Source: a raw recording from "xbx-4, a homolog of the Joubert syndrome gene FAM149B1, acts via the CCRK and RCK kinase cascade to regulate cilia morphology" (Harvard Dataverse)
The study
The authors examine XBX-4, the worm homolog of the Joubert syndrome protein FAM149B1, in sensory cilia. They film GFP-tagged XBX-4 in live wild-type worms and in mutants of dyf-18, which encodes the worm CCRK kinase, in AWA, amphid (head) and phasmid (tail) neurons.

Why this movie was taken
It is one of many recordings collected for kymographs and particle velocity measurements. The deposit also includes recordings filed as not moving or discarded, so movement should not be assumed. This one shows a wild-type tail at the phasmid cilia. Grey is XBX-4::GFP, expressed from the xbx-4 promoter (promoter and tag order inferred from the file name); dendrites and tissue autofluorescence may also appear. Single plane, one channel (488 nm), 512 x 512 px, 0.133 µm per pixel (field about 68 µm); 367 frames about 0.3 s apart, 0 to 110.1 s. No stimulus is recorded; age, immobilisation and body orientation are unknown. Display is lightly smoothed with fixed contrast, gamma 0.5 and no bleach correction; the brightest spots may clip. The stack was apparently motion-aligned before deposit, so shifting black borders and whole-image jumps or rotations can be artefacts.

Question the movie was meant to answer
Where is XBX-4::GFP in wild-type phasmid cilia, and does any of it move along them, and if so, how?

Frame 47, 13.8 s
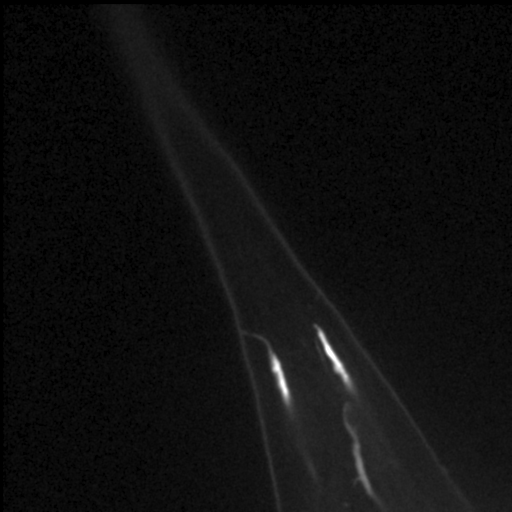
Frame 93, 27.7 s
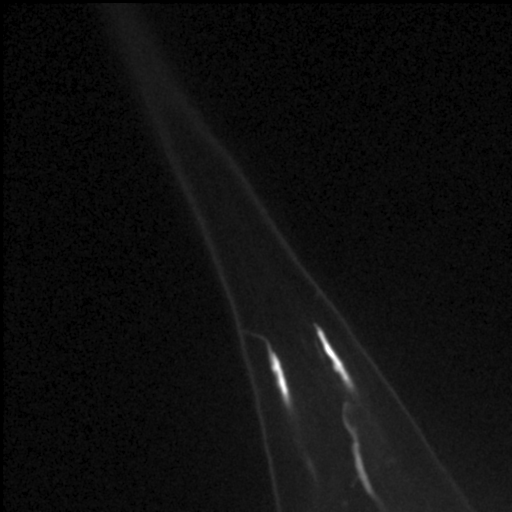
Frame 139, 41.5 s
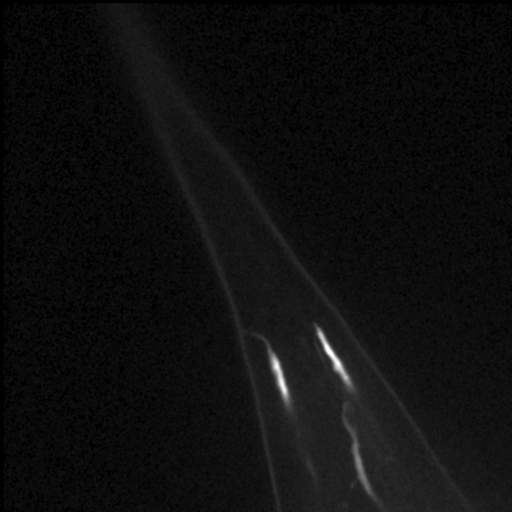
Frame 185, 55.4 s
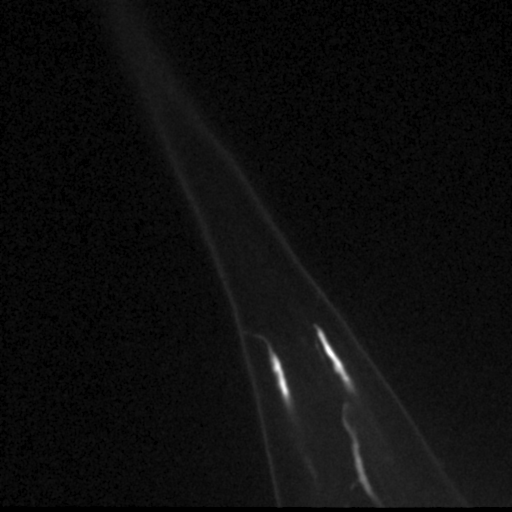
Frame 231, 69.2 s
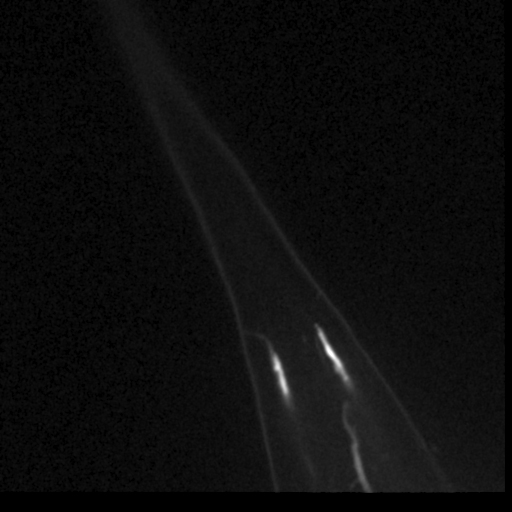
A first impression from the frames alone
A minor fraction of wild-type XBX-4::GFP moves tipward at IFT-like speed through a much larger stationary pool. Seen during the notes: patches only a few percent brighter than the shaft pass from base toward tip at about 0.7-1 µm/s, with clear cases near 17, 49, 62 and 67 s. The hooked process and cuticle show no such movement, which argues against alignment drift. Known from other work: anterograde IFT runs at about 0.7 µm/s in middle segments and faster where OSM-3 works alone. Inference: XBX-4 is partly IFT cargo, but most of it is bound or exchanging locally, so it does not behave like a core train component. This bears directly on how a CCRK-associated protein reaches its sites of action. The contact sheets are too sparse to show the tracks, so the claim rests on the full frame series.

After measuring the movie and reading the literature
A cilium protein moves toward the tip
In one of the two bundles of cilia filmed in a living worm's tail, faint patches of the Joubert-syndrome-related protein XBX-4 travel toward the tip at about 0.7-1 micrometre per second, the speed of the cilium's known transport system, but this was clear in only 3 of 8 normal bundles examined.

XBX-4, the worm relative of the Joubert protein FAM149B1, acts with the kinase DYF-18/CCRK. The first reader saw faint XBX-4::GFP patches running tipward in one phasmid bundle at the pace of intraflagellar transport (IFT), over a large static pool.

Missing tests first: no IFT marker, motor mutant or photobleaching recovery exists in this set, so the carrier and the state of the static pool cannot be tested.

The movement is real in 1 of the 2 bundles. In the outer right bundle, tipward energy is twice baseward (1.97; null 0.73-1.40). A window rule applied blindly to every bundle gives 2.21, p=0.001. Best speed is 0.7-0.8 µm/s; line fits give 14 tipward and 2 baseward, three at the reader's times.

Could processing have made it? The deposited stack is motion-aligned, smoothed and gamma-coded, and its sawtooth jumps draw slanted streaks at bright edges. Yet the bias is present in deposited jump-free frames (2.2 and 2.7) and survives removal of shared brightness and shifts (1.99 and 1.89). My kymographs average across a bundle, which blurs tracks but gives them no direction. Cuticle, background and left cilium show none; the hooked process is borderline (1.16). Injected tracks show that about 4% events would have been found.

Against: the last third is not significant (1.46, p=0.09; signal bleached to 38%), and one short registered window lies inside the two-sided null.

Replication is mixed. Both bundles of wt_206 show it at 0.85-1.0 µm/s, also in unregistered frames, so 3 of 8 wild-type bundles. But those windows came from a scan of 44 (9 below p=0.05, about 2 expected), and under the blind rule only the main bundle passes, 1 of 10. wt_222 is weak and wt_218 negative. One of two dyf-18 movies shows slower streaks in one window only, so no mutant comparison is claimed.

IFT is the best reading, by inference. The speed equals published middle-segment IFT (0.75-0.79 µm/s), not distal (1.19-1.30; PMC3112216). 'Minor fraction' is unmeasured, because dense even trains would vanish into the mean. 'Bound or exchanging' and 'not a core train component' are untested. Retrograde movement was not seen but would be hard to see at 0.3 s per frame.

The finding is not new: the deposit describes kymographs of XBX-4::GFP movement with particle velocities in phasmid cilia. The paper could not be opened. Nothing is established as new.

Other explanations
1. Alignment drift or sawtooth. About 3%. For: raw one-way drift plus jumps makes slanted streaks at the tip edge. Against: the bias is in jump-free deposited windows, survives regression of the shifts, and the left cilium with the same jumps lacks it.
2. Focus wobble or bending seen as a travelling wave. About 4%. For: both cilia change brightness along their length with focus. Against: removing common and left-cilium brightness leaves 1.99 and 1.89.
3. Fixed camera pattern drifting through the registered stack. About 1%. Against: bias present in deposited frames with little drift. It may explain the slow streaks elsewhere, which I did not test.
4. Chance or window choice. About 2% for the main bundle (blind rule p=0.001), but a serious rival for dyf-18_153 and a partial one for wt_206.
5. Real transport not by IFT trains (vesicle or another motor). About 15%. For: no IFT marker, and one bundle of two. Against: speed matches IFT.

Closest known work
Nearest on the same subject: the deposit record 10.7910/DVN/FJNQCT (opened): same protein, cilia and movement, velocities quantified. Its paper PMC8692433: tried, not openable.
Nearest paper opened: PMC3112216: anterograde IFT-dynein subunits at 0.75-0.79 µm/s in middle and 1.19-1.30 in distal segments, DYRB-1::GFP in phasmids. Same: speed and direction. Differs: other proteins, retrograde movement clearly seen.
PMC8185565 (opened): Joubert protein CEPH-41 shows no IFT-like motility, while ARL-13 moves both ways; other proteins.
PMC11043347 (opened): single-molecule phasmid IFT; no XBX-4 in passages read.
PMC13126320 and PMC9391949 (opened): xbx-4 behaviour and kinase genetics; no XBX-4 movement in passages read.
Left as new: nothing established; only the low contrast and bundle-to-bundle difference, not shown to be biological.

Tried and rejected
First kymograph of the deposited stack: dominated by alignment sawtooth, and unfiltered line scans favoured high speeds in both directions because of shared flicker. Slow parallel streaks (roughly 0.1-0.2 µm/s) in the bright shaft and dyf-18_187: possibly fixed pattern plus drift, not tested. A spot drifting baseward near the base at about 22-28 s: not pursued. Hook lower end: invalid where the black border enters. Wild type versus dyf-18 speed: one mutant bundle, fails the blind rule, not claimed. One blind window rule for all bundles: passes only the main right bundle.

